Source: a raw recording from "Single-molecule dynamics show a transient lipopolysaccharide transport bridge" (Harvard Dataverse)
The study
The authors film single dye-labelled subunits (LptA, B, C, D or E) of the machine that carries LPS from the inner to the outer membrane, in bacteria inferred to be live Escherichia coli. Fast recordings (0.1 s per frame) are for tracking; slower ones (0.5-1.3 s) are for spot lifetimes. Other sets test LptC variants, an LptC-LptA fusion or LpxC inhibition.

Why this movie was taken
It is one of many tracking recordings of the separate subunits, here LptD, the outer-membrane barrel, in untreated cells. Grey shows fluorescent LptD; tag and dye are unknown. Cell outlines are not shown. TIRF lights only the side of each cell next to the coverslip. Single panel, 150 consecutive frames, 0.10 s apart, 0-14.9 s, the start of a 60 s recording; no stimulus is recorded. A spot-rich 30.7 µm square was cropped and enlarged 2x (0.080 µm per pixel), lightly smoothed, with a static background subtracted and fixed contrast; no bleach or drift correction. The brightest objects saturate. Spots may vanish by bleaching, blinking or leaving the lit zone; some may be dye stuck to glass. Brightness and spot counts cannot be compared between movies.

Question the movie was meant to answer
How do individual labelled LptD spots behave over time in untreated cells: do they move, and if so how far and in what manner?

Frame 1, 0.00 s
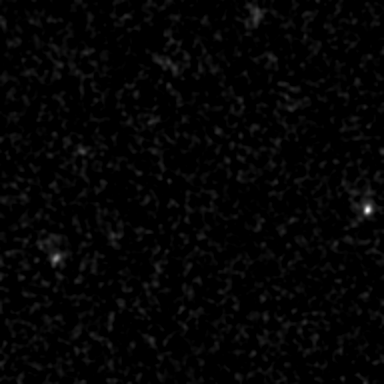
LptD is the exit of a bridge that carries LPS across the cell envelope. From other work, LptB2FG in the inner membrane uses ATP to extract LPS and push it onto LptC, then along a periplasmic chain of LptA. LptD's periplasmic domain receives it, and its 26-stranded barrel, plugged by the lipoprotein LptE, inserts LPS into the outer leaflet of the outer membrane. A complete bridge ties LptD to the inner-membrane motor. Even without one, LptD sits in a stiff, protein-crowded, LPS-rich membrane where other barrel proteins in E. coli are usually confined and barely diffuse. Tracking single LptD molecules therefore asks how freely the exit moves. Little movement alone would not prove that it is part of a bridge, because the outer membrane could hold it too.

At the start, few labelled LptD molecules are visible: one intense, compact spot and a weaker one far across the field, with a few fainter patches barely above background. The compact spot suggests a source that moved little during the 0.1 s exposure, but one frame cannot show mobility. The brightest may hold several dyes, and with no cell outlines, dye stuck to glass remains possible. The dark areas may still contain cells with unlabelled or out-of-reach LptD.

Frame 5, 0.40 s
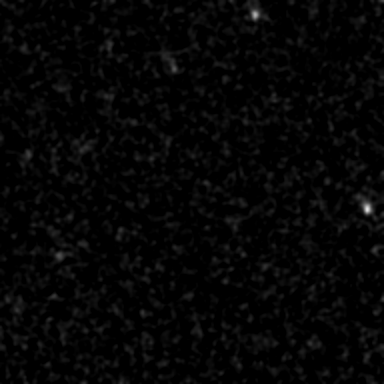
LptD so far looks largely held in place, though not equally tightly. The brightest molecule or cluster stays within about 0.1 µm over 0.4 s. LptD near the upper edge changes from a diffuse patch to a compact spot within 0.1 s, then shifts over roughly 0.3 µm without leaving its site. The diffuse start could be a dye leaving a dark state or a mobile molecule being caught, but one blurred frame cannot separate these. LptD confined by the crowded outer membrane or tethered to a bridge fits both sites; dye on glass fits the stiller one best, although several dyes lighting up in turn could also shift the other's centre.

The weaker LptD across the field creeps in small, mostly same-direction steps, ending about 0.3 µm from its start while dimming. The steady spot does not shift with it, which argues against whole-field drift. It may be diffusing slowly in the membrane, or its cell may be shifting; with a fading signal and only five positions, neither directed transport nor a diffusion rate can be claimed.

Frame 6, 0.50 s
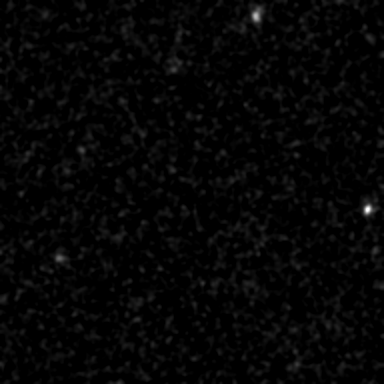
LptD remains held near its sites over this 0.1 s. The brightest molecule or cluster moves by only about 0.1 µm and the one near the upper edge by about 0.15 µm. Both stay compact enough to follow, as expected for a barrel confined by its crowded membrane or anchored through a bridge. Neither explanation gains ground, and dye fixed to glass still fits the stiller spot.

The creeping LptD across the field is still visible and no longer fading, so its earlier dimming was probably flicker, blur from movement or a change in depth rather than bleaching. It steps about 0.2 µm, partly back toward where it started, and that is more than can easily be blamed on locating a weak signal. All three LptD spots shift slightly the same way, so a small shared movement of the sample of up to 0.1 µm may be included. Longer tracks are needed to separate confined jitter from slow diffusion.

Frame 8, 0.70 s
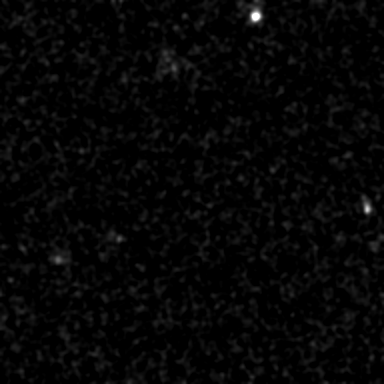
LptD still holds position, but its sites now behave differently from one another. The LptD near the upper edge stays within about 0.1 µm while its signal roughly doubles with almost no narrowing. More light therefore reaches the camera from this site: a dye may have left a dark state, or the site may sit deeper in the lit zone. Reduced jiggling alone would have concentrated the light without adding to it.

The formerly brightest LptD looks a little dimmer and stretched toward one side, but the drop is small enough to be photon noise and its core shifts by only about 0.1 µm. A fainter source beside it could make the tail; there is no escape from confinement.

The weak LptD steps by 0.1-0.2 µm and broadens, with no net progress, which weakens the case for steady directional motion. Jitter of the molecule within each exposure would spread its light like this. With no shift common to all three, the possible sample movement noted earlier does not continue.

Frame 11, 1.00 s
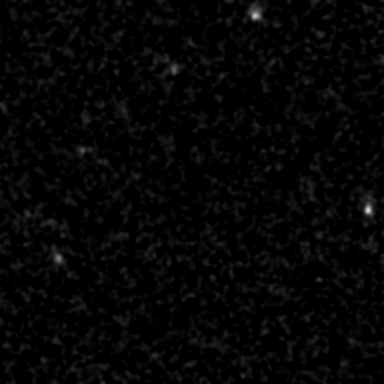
LptD stays at its sites, and the molecule that seemed to creep is better described as jittering inside a small patch. The weak LptD swings by about 0.4 µm between 0.80 and 0.90 s, yet by 1.00 s it is back within 0.1 µm of its 0.70 s position. Its swings are wider than expected from locating so faint a signal, so it is probably moving within a patch a few tenths of a micrometre across, without the net drift suggested earlier. LptD loosely held in the membrane would do this; dye fixed to glass would not.

The LptD near the upper edge stays bright until 0.80 s, then drops sharply by 0.90 s and remains dimmer and broader, shifted by about 0.1-0.2 µm. One of several dyes may have gone dark, or the site may have tilted deeper in the lit zone. LptD's formerly brightest spot is compact and has not escaped.

A fourth, faint LptD below the upper edge, weakly present since about 0.10 s, is now easier to see and holds within about 0.1 µm. A fainter source about 1 µm away gives the diffuse patch around it. Crowding and bridge tethering both still fit.

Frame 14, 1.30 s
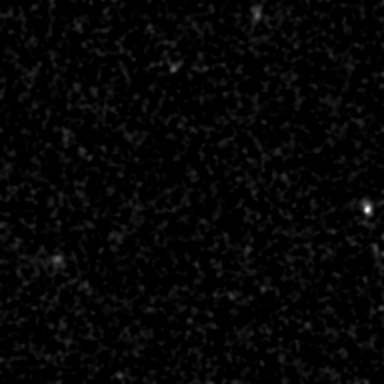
The once-creeping LptD appears to settle. After swinging over several tenths of a micrometre up to 0.90 s, it stays within about 0.1 µm at 1.00-1.30 s and tightens into a sharper spot at 1.20 s. A loosely held LptD being trapped by its neighbours, or captured into a bridge, would look like this. So would a second dim emitter nearby going dark, and four exposures are few.

The LptD near the upper edge is still clear at 1.10 s, nearly disappears by 1.20 s, and returns only as a faint, stretched spot at 1.30 s. A second abrupt drop after the one at 0.90 s fits a site carrying several dyes that bleach or blink, although a move deeper out of the lit zone is possible. Its remaining light lies about 0.1 µm from the former core, so LptD need not have moved.

The brightest LptD stays still, and the fourth, faint one persists in place, so a field-wide loss of focus is unlikely. Crowding and bridge tethering remain unresolved.

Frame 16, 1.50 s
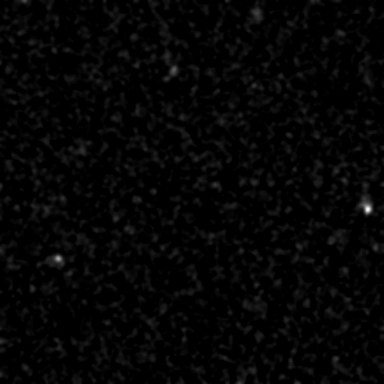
LptD stays held in place over this 0.2 s, and the site that lost most of its signal is still dim. The LptD near the upper edge keeps only a faint, diffuse remnant that stays within about 0.2 µm. A remnant that neither recovers nor travels fits some of its dyes having bleached or entered a longer dark state, leaving one or more still emitting, better than LptD leaving the site. A deeper position in the lit zone is still possible.

The once-creeping LptD is compact at 1.40 and 1.50 s and has stayed within about 0.1 µm since 1.00 s, so its settling persists; its brightness changes are no larger than photon noise would give. The fourth, faint LptD dims and shifts by about 0.2 µm, close to what can be located at that signal.

The brightest LptD's core moves less than 0.1 µm, with a faint extension beside it again at 1.50 s on the same side as before. With the core fixed, a dim second source about 1 µm away is more likely than the core molecule itself moving.

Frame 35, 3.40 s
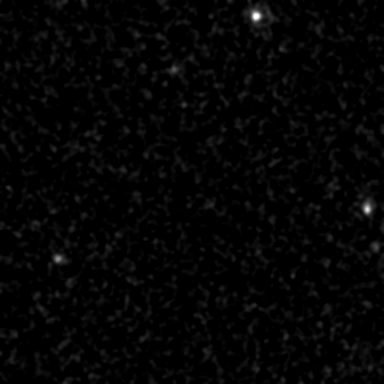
LptD remains confined over this longer 1.9 s interval: the four sites followed so far all end within about 0.2 µm of where they began. A membrane protein diffusing freely at 0.1 µm²/s, a rate plausible for the inner membrane, would typically travel almost 0.9 µm in that time. The displacements do not grow with elapsed time, which argues for trapping rather than slow wandering. The once-creeping LptD has not loosened again. The outer-membrane barrel FepA is likewise confined in live E. coli, to a patch of roughly 0.2 µm radius [PMC5147803], so LptD needs no bridge to be held this way.

The LptD near the upper edge is bright again by 1.80 s, at the same place, and stays visible with fluctuations through 3.40 s. This corrects the earlier leaning toward bleaching: its dye or dyes probably entered a reversible dark state, or the site briefly sat deeper in the lit zone.

A fifth, faint LptD, about 3 µm from the steady spot near the side edge, sits barely above noise through most of the interval and is clearest around 2.4-3.0 s. Its apparent shifts of about 0.3 µm are within error for so dim a signal.

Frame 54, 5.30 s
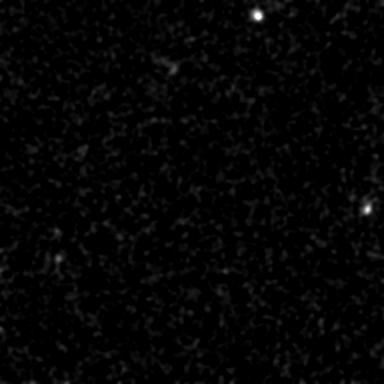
LptD stays confined for another 1.9 s while the site near the upper edge goes through a second dim-and-recover cycle. Its signal is strong at 3.70 s, faint by 4.00 s, partly restored by 4.70-5.00 s and bright again at 5.30 s, always within about 0.2 µm of the same point. A molecule that diffused away would be unlikely to return so exactly, so the dyes probably switch reversibly or the site tilts in depth. The intermediate levels fit several dyes or gradual depth changes better than a single dye switching fully on and off.

The other three established LptD sites end within about 0.15 µm of their 3.40 s positions. Read as free diffusion, that would mean roughly 0.003 µm²/s or less, and localisation error could account for much of it. The fifth, faint LptD remains at its place on average; its comings and goings are no larger than noise. Another very faint site about 1.7 µm from the upper-edge LptD becomes detectable after about 4 s, close to background. Membrane crowding and bridge tethering both still fit, as does dye on glass for the stillest sites.

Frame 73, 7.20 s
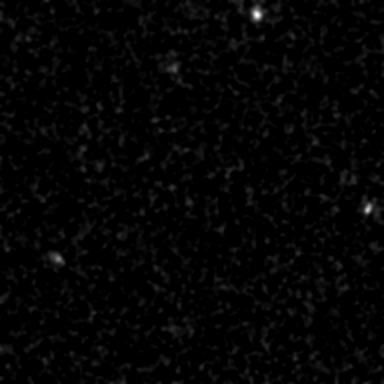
LptD stays confined for another 1.9 s, and the faint fifth molecule fits the same picture. It hovers near the noise, clearest at 6.90 s, and each time it can be located it lies about 3 µm from the steady LptD near the side edge, repeating to within roughly 0.2 µm. Its earlier 0.3 µm shift was therefore more likely localisation error than travel.

The LptD near the upper edge dims by 5.90 s and falls lowest at about 6.0-6.1 s, recovers unevenly and is bright again by 6.70-6.90 s, ending within 0.1-0.2 µm of its start. This third cycle at a fixed site again favours reversible dye switching or changing depth over escape. Its neighbours do not dim with it, so the cause is local to this site. The steady side-edge LptD and the fourth LptD also end within about 0.15 µm.

The once-creeping LptD looks stretched at 7.20 s, but its centre is within 0.1 µm of its usual place. Photon noise, motion within the exposure or a dim neighbour could cause this; one frame cannot tell. Crowding and bridge tethering remain unseparated.

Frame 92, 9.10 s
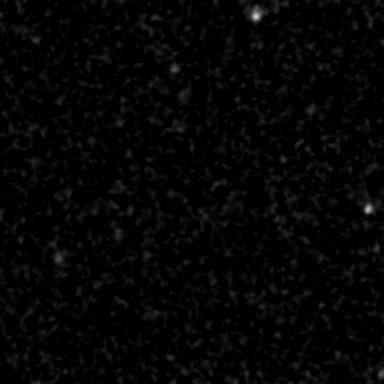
LptD's established sites stay confined through another 1.9 s, but fainter sites now switch abruptly. A faint LptD about 9 µm from the once-creeping one, steady in place since the start, loses about three-quarters of its signal at 7.90 s and stays low through 9.10 s. A sharp drop without travel fits bleaching or a long dark state better than LptD leaving; a depth change is possible. At 8.10 s another faint source lights up about 8.9 µm from the side-edge LptD and recurs in place, and at 8.10-8.20 s one lights up at the lower corner and stays on, cut by the field edge. Dyes leaving dark states, or LptD entering the lit zone, could do this.

The upper-edge LptD fades from 7.80 s almost to nothing at 8.10 s, recovers unevenly in place, is bright at 8.90 s and dips again at 9.00 s. The side-edge LptD stays bright, so this is not a field-wide loss of focus. A tail reaches about 1 µm from its core at 8.50 s while the core stays fixed, as a dim second source would produce.

The once-creeping LptD stays within about 0.1 µm, so its stretch at 7.20 s was not the start of an escape.

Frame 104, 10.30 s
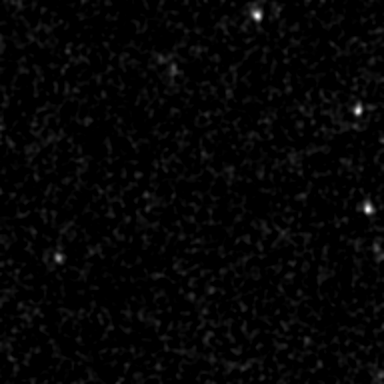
LptD stays confined at the established sites, but a bright new LptD signal appears abruptly. It is already compact at 10.20 s, stays put at 10.30 s about 8 µm from the steady side-edge LptD, and was undetectable there at 10.10 s. Its dye may have left a dark state, or a molecule or cell may have entered the lit zone; two frames cannot tell. The weak patch that lit up at 8.10 s, about 3.7 µm away, stays on in place through most of the interval and is still faintly there afterwards. Travelling that far in 0.1 s would need diffusion of order 30 µm²/s, implausible for an outer-membrane barrel, so the two are separate sources.

The side-edge LptD's flanking light reaches about 1 µm at 9.70 s and is shorter through 10.30 s, while the core holds within about 0.1 µm; a dim second source at a fixed place still fits. The upper-edge LptD stays mostly dim from about 9.2 s, apart from a brief peak at 9.70 s, and is bright again in place by 10.30 s. The corner site stays on throughout. Crowding and bridge tethering remain unseparated.

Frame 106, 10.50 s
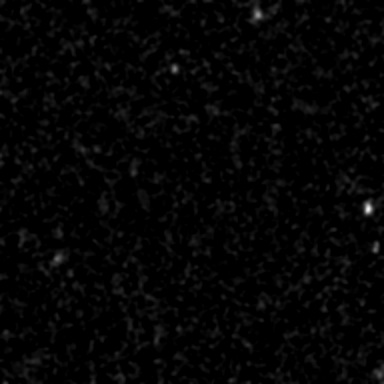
The newly seen LptD signal disappears as quickly as it came, without visible travel. It dims sharply at 10.40 s while staying within about 0.1 µm of its 10.30 s position, and is undetectable by 10.50 s, with no comparable spot appearing beside it. A dye that briefly left a dark state and then switched off or bleached, partway through the 10.40 s exposure, would give this sequence. A cell or molecule touching the lit zone for about a quarter of a second would too, so this brief signal cannot be read as an LptD lifetime or as release from a bridge.

The established LptD stays confined. The upper-edge LptD dims from 10.30 s and shifts by up to about 0.15 µm, while the side-edge core stays bright and fixed and the once-creeping LptD holds within 0.1 µm. The fourth LptD is compact at 10.50 s, and the fifth is at its known place about 3 µm from the side-edge core; both changes are small enough to be photon noise. Crowding and bridge tethering remain unseparated.

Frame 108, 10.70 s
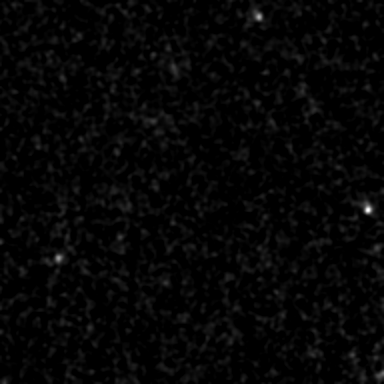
LptD stays confined over this 0.2 s, but the upper-edge LptD shows real movement within its patch. It shifts by about 0.2 µm at 10.60 s while dim, and is still about 0.15 µm from its usual centre at 10.70 s as it brightens. A position kept for more than one exposure is hard to blame on noise alone: LptD may be wandering inside a small confining zone, or one of several dyes at slightly different places may dominate the light. The side-edge core and the once-creeping LptD, by contrast, end within about 0.1 µm of their starts.

The fourth and fifth LptD dim at their known positions, while the side-edge core stays bright. Changes this small at such weak signals could be photon noise.

A faint signal appears about 5 µm from the fourth LptD at 10.60 s, and weaker light remains at the same point at 10.70 s. It is too dim to show whether it moves. A dye leaving a dark state or LptD entering the lit zone could produce it. Crowding and bridge tethering remain unseparated.

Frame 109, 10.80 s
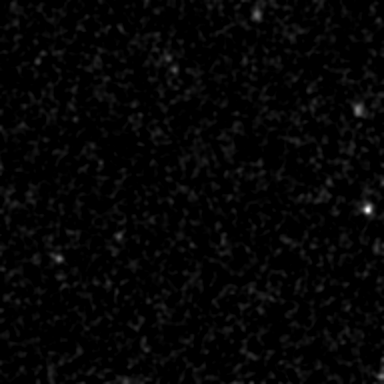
LptD stays confined at the established sites, while a labelled LptD signal reappears within one 0.1 s step about 8 µm from the steady side-edge molecule. It lies within about 0.1 µm of the brief signal seen at 10.20-10.40 s, so it is probably the same site switching back on after a few dark exposures. If so, its loss at 10.50 s was not final bleaching or departure. Reversible dye blinking or repeated visits to the lit zone fit better. It is now slightly elongated, which could reflect motion during the exposure or photon noise.

The upper-edge LptD dims and moves back by about 0.2 µm to its usual centre, so its displacement at 10.60-10.70 s did not lead to an escape. The once-creeping LptD stays in place and the side-edge core holds within 0.1 µm. The fourth LptD keeps its position, and the second faint spot about 1 µm away is probably the dim source that has given it a diffuse flank since the start. Crowding and bridge tethering remain unseparated.

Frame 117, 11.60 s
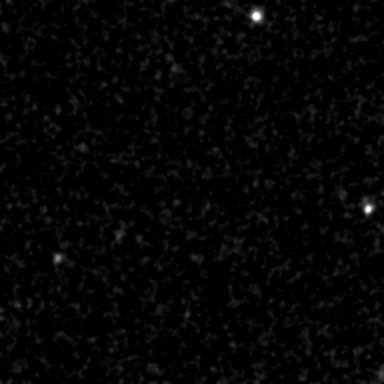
LptD's blinking site switches brightly on and off again without visible travel, while the established sites stay confined. About 8 µm from the side-edge LptD, the signal that returned at 10.80 s tightens into a bright, compact spot at 10.90 s, so its elongation then did not lead to an escape. By 11.10 s it has almost vanished, but faint light recurs within about 0.2 µm through 11.50 s. This strengthens the case for one fixed site whose dye or dyes switch reversibly; repeated dips into the lit zone remain possible. The weak patch 3.7 µm away also flashes at 11.10 s while that remnant persists, which supports separate sources.

The upper-edge LptD stays dim until 11.20 s, then climbs over about 0.4 s to a bright, compact spot within about 0.1 µm of its start. A stepped recovery fits several dyes or a gradual depth change better than a single dye switching on. The side-edge and once-creeping LptD also hold within about 0.1 µm. Crowding, tethering and glass-bound dye remain unseparated.

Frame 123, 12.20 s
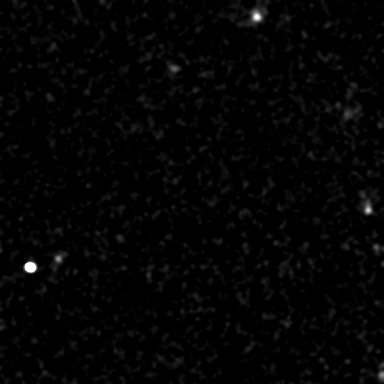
LptD stays confined at its established sites, while an extremely bright, saturated signal appears in a single exposure at 12.20 s, about 2.4 µm from the once-creeping LptD. Nothing was detectable there at 12.10 s, and no approaching spot precedes it. The once-creeping LptD keeps its own position and brightness, so it did not jump there. The signal's edge falls off more steeply than that of any LptD spot, with no halo although it is several times brighter. Light from a dye cluster would be blurred by the microscope like every other spot, so a cosmic-ray hit on the camera is the likeliest cause.

The blinking LptD 8 µm from the side-edge molecule lights up weakly again at 11.90 s, about 0.3 µm from its usual place, with traces at 12.10 s, so it had not bleached. The upper-edge LptD is only moderately dimmer at 11.80-11.90 s, recovers by 12.00 s and ends within about 0.1 µm of its start. The side-edge core holds within 0.1 µm with faint light still beside it, and the corner LptD is bright at 12.20 s. Crowding and bridge tethering remain unseparated.

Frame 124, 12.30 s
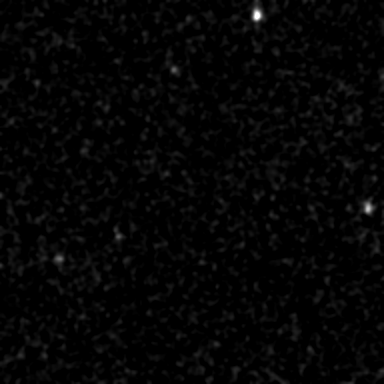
LptD stays confined at its established sites, and the intense signal seen at 12.20 s leaves nothing behind. It lasted one exposure, with no remnant or similarly bright spot elsewhere, so a cosmic-ray hit on the camera remains the likeliest explanation. This event should not count as LptD binding or release.

The corner LptD, on since about 8.1-8.2 s, goes dark in a single step: it is bright at 12.20 s and near background at 12.30 s. A dye that bleached or entered a dark state would switch off this sharply; LptD leaving the lit zone in under 0.1 s is possible but less likely for so steady a signal.

The once-creeping, upper-edge, side-edge and fourth LptD shift by no more than about 0.15 µm, close to localisation error. The blinking site 8 µm from the side-edge LptD is faint.

A faint signal about 5 µm from the once-creeping LptD sharpens at 12.30 s. Weak light has been present at that point since the start of the movie, so it is probably another dim LptD held in place rather than noise.

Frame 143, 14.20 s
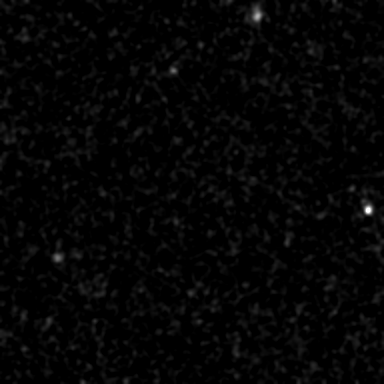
LptD's established sites stay confined for another 1.9 s, all four ending within about 0.15 µm of where they began, while a new LptD site switches on. At 12.80 s a faint source appears about 5 µm from the once-creeping LptD, where nothing was detectable before. It stays at one point to within about 0.1-0.2 µm through 14.20 s, brightest at 14.00 s, with one nearly dark exposure at 13.50 s. An abrupt start followed by a fixed position fits a dye leaving a dark state, or LptD arriving in the lit zone and being held at once; the movie cannot tell these apart.

The upper-edge LptD goes through two more dimming cycles, lowest near 12.5 and 13.5 s, and returns each time to within about 0.1-0.2 µm. The side-edge LptD stays bright throughout, so dye switching or local depth changes again fit better than a field-wide focus shift. Haze recurs on the same side of its fixed core, as a dim neighbour, or diffuse light from its own cell, would produce.

The faint signal that sharpened at 12.30 s persists weakly in place until about 14 s, then fades toward background. The corner LptD stays dark. Crowding and bridge tethering remain unseparated.

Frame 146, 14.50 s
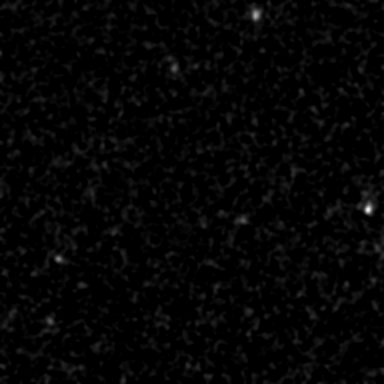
LptD stays confined over this 0.3 s, and the site that switched on about 5 µm from the once-creeping LptD stays on. It is clear at 14.30 s, weaker but still above background at 14.40 s and clear again at 14.50 s within about 0.1 µm. Persistence at one point makes a real, held LptD far more likely than noise; the dip is no larger than so weak a signal would give by chance.

The upper-edge LptD brightens by 14.30-14.40 s, then dims in place, its centre about 0.1 µm to one side of where it was. The side-edge core and the once-creeping LptD also move no more than about 0.1 µm, and haze again flanks the same side of the core. The fourth LptD, faint and stretched, shifts by about 0.2-0.3 µm, near what can be located at that signal, so this is not an escape.

A dim patch appears at 14.50 s about 10 µm from the side-edge LptD; one exposure cannot establish another molecule. Crowding and bridge tethering remain unseparated.

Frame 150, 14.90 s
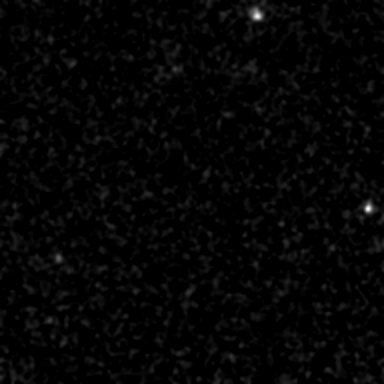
LptD stays confined to the end of this clip. The upper-edge LptD is dim and stretched at 14.60 s, then bright and compact from 14.70 s, ending about 0.1 µm from its start. The side-edge core also holds within 0.1 µm; at 14.80 s its flanking haze looks like a faint lobe about 1 µm away, which fits a dim neighbour better than a moving core.

The once-creeping and fourth LptD dim in place at the last exposure. The site that switched on at 12.80 s is clear at 14.70 s. A faint patch about 2 µm from it at 14.80 s looks like a jump, but weak light remains at the original point in that same exposure and at 14.90 s, so the two should not be linked. The patch first seen at 14.50 s does not persist as a clear spot.

Across 14.9 s, trackable LptD moves very little, but not identically. The side-edge LptD, and the once-creeping one after 1.00 s, scatter no more than locating error allows, whereas the upper-edge LptD wanders about 0.05 µm in each direction beyond it. Crowding and bridge tethering remain possible; comparing LptD with its partners or with LpxC-inhibited cells could help separate them.

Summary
LptD is the outer-membrane exit of the LPS machine. From other work, LptB2FG extracts LPS from the inner membrane using ATP, LptC and LptA carry it across the periplasm, and the LptD barrel, with LptE, inserts it into the outer leaflet. In this movie, labelled LptD stayed at its sites. Four were followed from the first 0.1 s, and each kept its mean position to within about 0.1 µm. One changed: the weak LptD swung over several tenths of a micrometre until 0.90 s, then stayed tightly held from 1.00 s to the end. The upper-edge LptD brightened and dimmed repeatedly in place (lowest near 1.5, 4.1, 6.1, 8.1, 12.5 and 13.5 s), while the other three changed little more than photon noise. Fainter sites switched in steps at fixed positions: one dropped at 7.90 s, two came on at 8.10-8.20 s, the corner one of these went off at 12.30 s, and another came on at 12.80 s. One flashed at 10.20-10.40 and 10.80-11.00 s, with faint recurrences to 12.10 s. The single-exposure flash at 12.20 s was almost certainly a camera hit.

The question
Largely yes for the trackable spots. The side-edge LptD and, after 1.00 s, the once-creeping one show no motion beyond localisation error (0.03-0.05 µm per axis) and a shared drift of about 0.06 µm. The upper-edge LptD does move: its mean-square displacement rises to about 0.02 µm² within 0.5 s and then stays flat, as expected for wandering in a patch of about 0.1 µm, or for several dyes switching at slightly different places. Free diffusion at 0.1 µm²/s would carry them about 2.4 µm in 14.9 s; in a companion recording, most long-tracked LptC spots did spread, by about 0.3-0.9 µm in 2 s, so such motion would have been seen. The movie cannot say whether crowding or a bridge holds LptD, and glass-bound dye remains possible for the stillest spots. Fast molecules smeared below detection could be missed.

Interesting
1. The once-creeping LptD went from loose to tight at about 1.0 s with little change in total light. It could be LptD captured into a bridge or wedged among other barrels; a second emitter going dark is the main alternative. One event gives low confidence about cause. Frequency of such transitions with and without LptA or LpxC inhibition would test it.

2. The upper-edge LptD fluctuates in total light at nearly constant width and wanders more than the others. A cluster of several labelled LptD is plausible, since LptD forms islands in the outer membrane [PMC11912417]; depth change is the alternative. Photobleaching-step counting and a second dye would test it.

3. Faint light sits about 1 µm from the side-edge core, always on the same side, and a steady dim source sits about 1 µm from the fourth LptD. Two held LptD in one cell would fit, as would a neighbouring cell or diffuse cell light. Outer-membrane proteins and LPS are reported immobile on a scale of minutes [PMC11912417], so the membrane may hold LptD whether or not it is bridged. Depleting LptA or LptC, with unrelated barrel and glass-only controls, would test that.

